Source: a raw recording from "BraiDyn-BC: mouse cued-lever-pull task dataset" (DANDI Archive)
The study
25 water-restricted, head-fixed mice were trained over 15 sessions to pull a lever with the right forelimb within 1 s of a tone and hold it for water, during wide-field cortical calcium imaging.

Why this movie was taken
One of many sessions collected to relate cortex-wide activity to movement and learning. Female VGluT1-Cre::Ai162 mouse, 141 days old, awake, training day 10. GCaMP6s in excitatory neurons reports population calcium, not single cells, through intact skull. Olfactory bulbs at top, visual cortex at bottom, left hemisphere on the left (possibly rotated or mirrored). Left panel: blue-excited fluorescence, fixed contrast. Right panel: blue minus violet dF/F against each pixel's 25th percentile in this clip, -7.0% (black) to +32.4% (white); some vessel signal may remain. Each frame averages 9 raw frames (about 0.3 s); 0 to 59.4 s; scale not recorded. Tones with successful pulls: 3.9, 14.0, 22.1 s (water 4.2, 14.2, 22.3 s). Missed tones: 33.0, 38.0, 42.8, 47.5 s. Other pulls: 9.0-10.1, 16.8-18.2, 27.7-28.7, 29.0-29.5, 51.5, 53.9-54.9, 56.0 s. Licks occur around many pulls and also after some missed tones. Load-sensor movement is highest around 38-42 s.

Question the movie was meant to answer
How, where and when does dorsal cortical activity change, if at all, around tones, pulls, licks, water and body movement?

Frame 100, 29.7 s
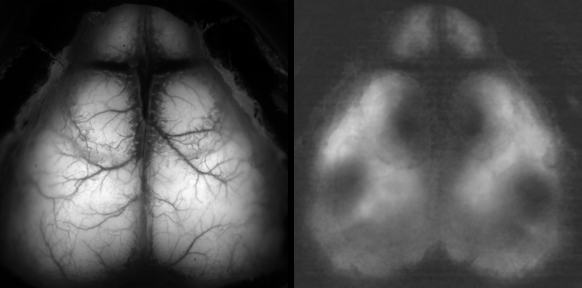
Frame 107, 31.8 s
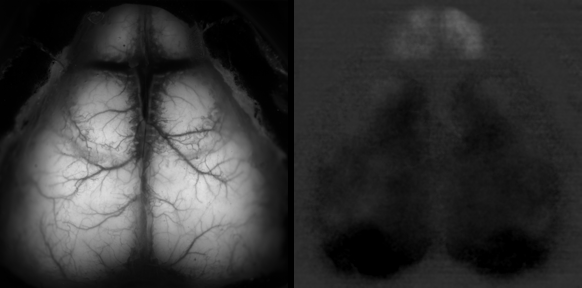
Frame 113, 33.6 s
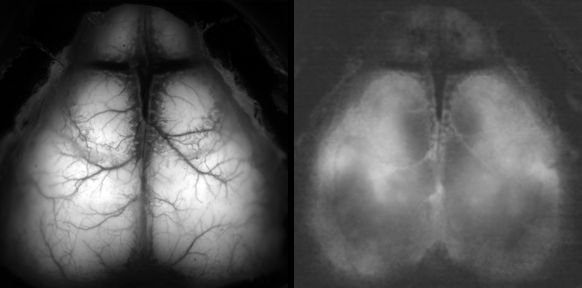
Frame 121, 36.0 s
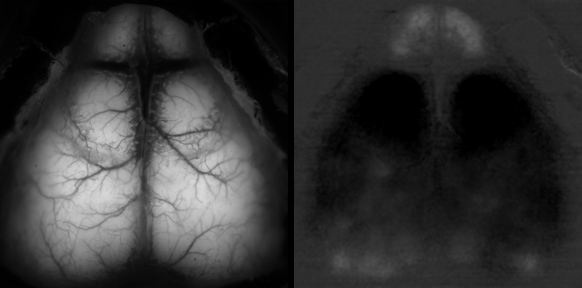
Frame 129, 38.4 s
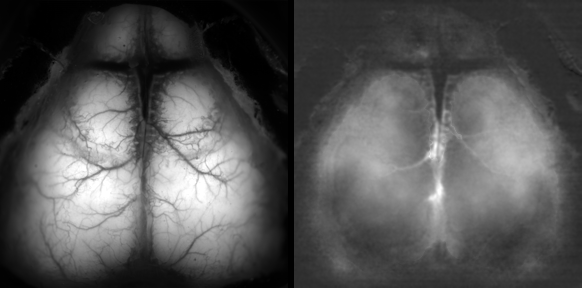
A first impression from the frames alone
Two separated oval regions switch together, opposite to mouth and limb cortex, as if a whisker network toggles with licking. Seen: when the anterolateral band and limb/trunk cortex are bright (15.0, 23.7, 28.8, 29.7 and 30.3 s), medial frontal ovals and barrel-like ovals are low together with fairly sharp borders. In the notes' lulls at 33.0, 37.5, 47.1 and 58.8-59.1 s, medial frontal and lateral foci rise together; they also lead at 53.1 s before the pull. Established: whisker motor cortex lies medially in frontal cortex and is reciprocally connected with barrel cortex. Inference: the paired foci and the paired dark ovals may be opposite states of one whisker sensorimotor network, engaged by whisking in lulls and before action, then relatively disengaged while the mouse licks or holds the lever. The lateral foci may lie slightly ahead of the barrel ovals, so identity is uncertain.

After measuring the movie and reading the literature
Paired whisker-like cortex areas brighten and dim together
In six of six recordings from four mice, a medial frontal patch and a side patch resembling whisker-touch cortex brightened and dimmed together; in the main recording both rose at every movement onset, but less than mouth and limb cortex, so they looked dark without having switched to a clear opposite state.

What could not be tested comes first: there is no whisker trace and no atlas registration in these movies, so that the ovals are whisker areas, and that whisking drives them, is inference.

What is seen is a pair. In this mouse a medial frontal and a lateral oval on each side are low (-0.9 to 2.0% and -0.2 to 3.8%) at 29.7-30.3 s, when anterolateral and limb cortex are at 10.6-21.7%, and high together at 53.1 s (16.2 and 13.6%) when those are at 1.3-2.8%. The two covary beyond shared signal in six of six recordings from four mice. Partial correlations are 0.39-0.88, above every time-shifted control, and a seed in one maps the other as a separate patch. In mouse #117 the result depends on where the regions are placed, and in the main movie the coupling without licks and pulls is weak (0.35).

The word 'opposite' is too strong. Raw correlations with mouth and limb cortex are positive. Both ovals rise at 10 of 10 movement onsets, then stay below mouth and limb cortex at 9 of 10. In 13 of 13 lick bouts they are lower than that cortex without falling below zero. There is a weak opposite phase: the medial oval dips under its pre-bout level at 5 of 10 onsets, the lateral at 2 of 10. Onsets were defined on mouth and limb cortex, which favours this contrast. The other movies give 24 of 36 for the medial and 19 of 36 for the lateral oval, and mouse #87 goes against it (2 and 1 of 7).

Is it licking? In the main movie the contrast follows body movement (-0.80, -0.76), with little left for licks (-0.15, -0.22), and it is present in lick-free rest. On day 1, however, licks matter beyond movement (-0.56, -0.59), and in #66 the lateral oval follows licks better than movement. Licking is not necessary, but it is not excluded as a contributor.

Two of the reader's details weaken. The 33.0 s frame coincides with a tone and is not preceded by a rise, and the lateral patches in pauses peak about 20 pixels in front of the dark ovals.

Averaging and baseline choice could not create the pair, and uncorrected blue shows it in the main movie; the violet channel was unavailable. Barrel-frontal coupling in spontaneous activity is published (PMC4909937; PMC5328594). The source paper notes that secondary motor cortex recovers quickly while mouth and nose cortex stays raised. What remains open is whether the few selective pause events are whisking or preparation; the dataset's face video could settle it.

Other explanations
1) Lick-related opposite state. For: day 1 and #66 BF lick terms survive load; main lick-aligned drop -8.5 (MF) and -6.0 (BF), shift p 0.00; MF falls below pre-bout level at 5/10 onsets. Against: positive raw correlations, no bimodality, the contrast follows load at rest without licks, main lick term small given load. ~15%, as a contribution. 2) Global-regression artefact: cannot make the pair, which survives without it in 6/6, <5%; it does create most of the negative limb correlation (-0.74 against raw +0.51), ~70% for that sign, not all (-0.33 remains). 3) Haemodynamic, vessel or motion residue: the midline vessel flashes at onset (frame 181), but focal patches are present in uncorrected blue in main. Violet channel not available, blue check not run in other movies; ~6%. 4) Shared dull recruitment by default: quiet-only coupling argues against it in 5/5 others, but main is only 0.35; ~20%. 5) Medial network wider than whisker motor cortex: the MF map includes the midline strip; ~35%. 6) Lull foci are a neighbouring face or whisker subregion (20 px offset); ~40%.

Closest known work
Nearest: PMC4909937 (opened), awake GCaMP6 wide-field in head-fixed mice: after global regression, barrel seeds gave expected long-distance connectivity to motor areas, with remote motor islands. Same: the pair. Differs: no movement-versus-pause contrast in the passages read. PMC5328594 (opened): spike-triggered maps of barrel neurons show barrel and motor cortex of both hemispheres in spontaneous activity. PMC8285666 (opened): whisker stimulus excites wS1, wS2, wM1, wM2 while tongue/jaw cortex is briefly suppressed; opposed whisker and mouth areas, but stimulus-evoked and trained. PMC5648115 (opened): awake GCaMP6 seed maps after global regression. PMC7332290 (opened): midline and lateral barrel areas before frontal and lateral motor cortex in rewarded lick trials. PMC4923135 (abstract only): global regression may create spurious negative correlations. Left as new: only the selective pause events and the load-related contrast in this task, neither established here.

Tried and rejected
Literal opposition as the main rule (raw correlations positive, 10/10 onsets rise; but late MF dip at 5/10); discrete switching (0.44); licking as necessary (rest); global regression as the source of the pair; blue-violet subtraction as the source in main; a lead of MF over BF (peak at lag 0; 0.77 against 0.52 on the two sides fits faster MF decay). My first 'not licking' wording was too wide and is narrowed after a check. A check failed on a syntax error and was rerun as a check. Data handling: 0.3 s averaging hides fast order but cannot create spatially separate pairs; the 25th-percentile baseline shifts each pixel by a constant and leaves correlations unchanged, but it sets what counts as below zero; 8-bit steps are about 0.15%; each clip is 60 s of a 30-min session, so counts are small. No repeated frames, 0.02% saturated and 0.27% black pixels. ROIs were chosen on main frames; in the other movies they were placed by geometry.

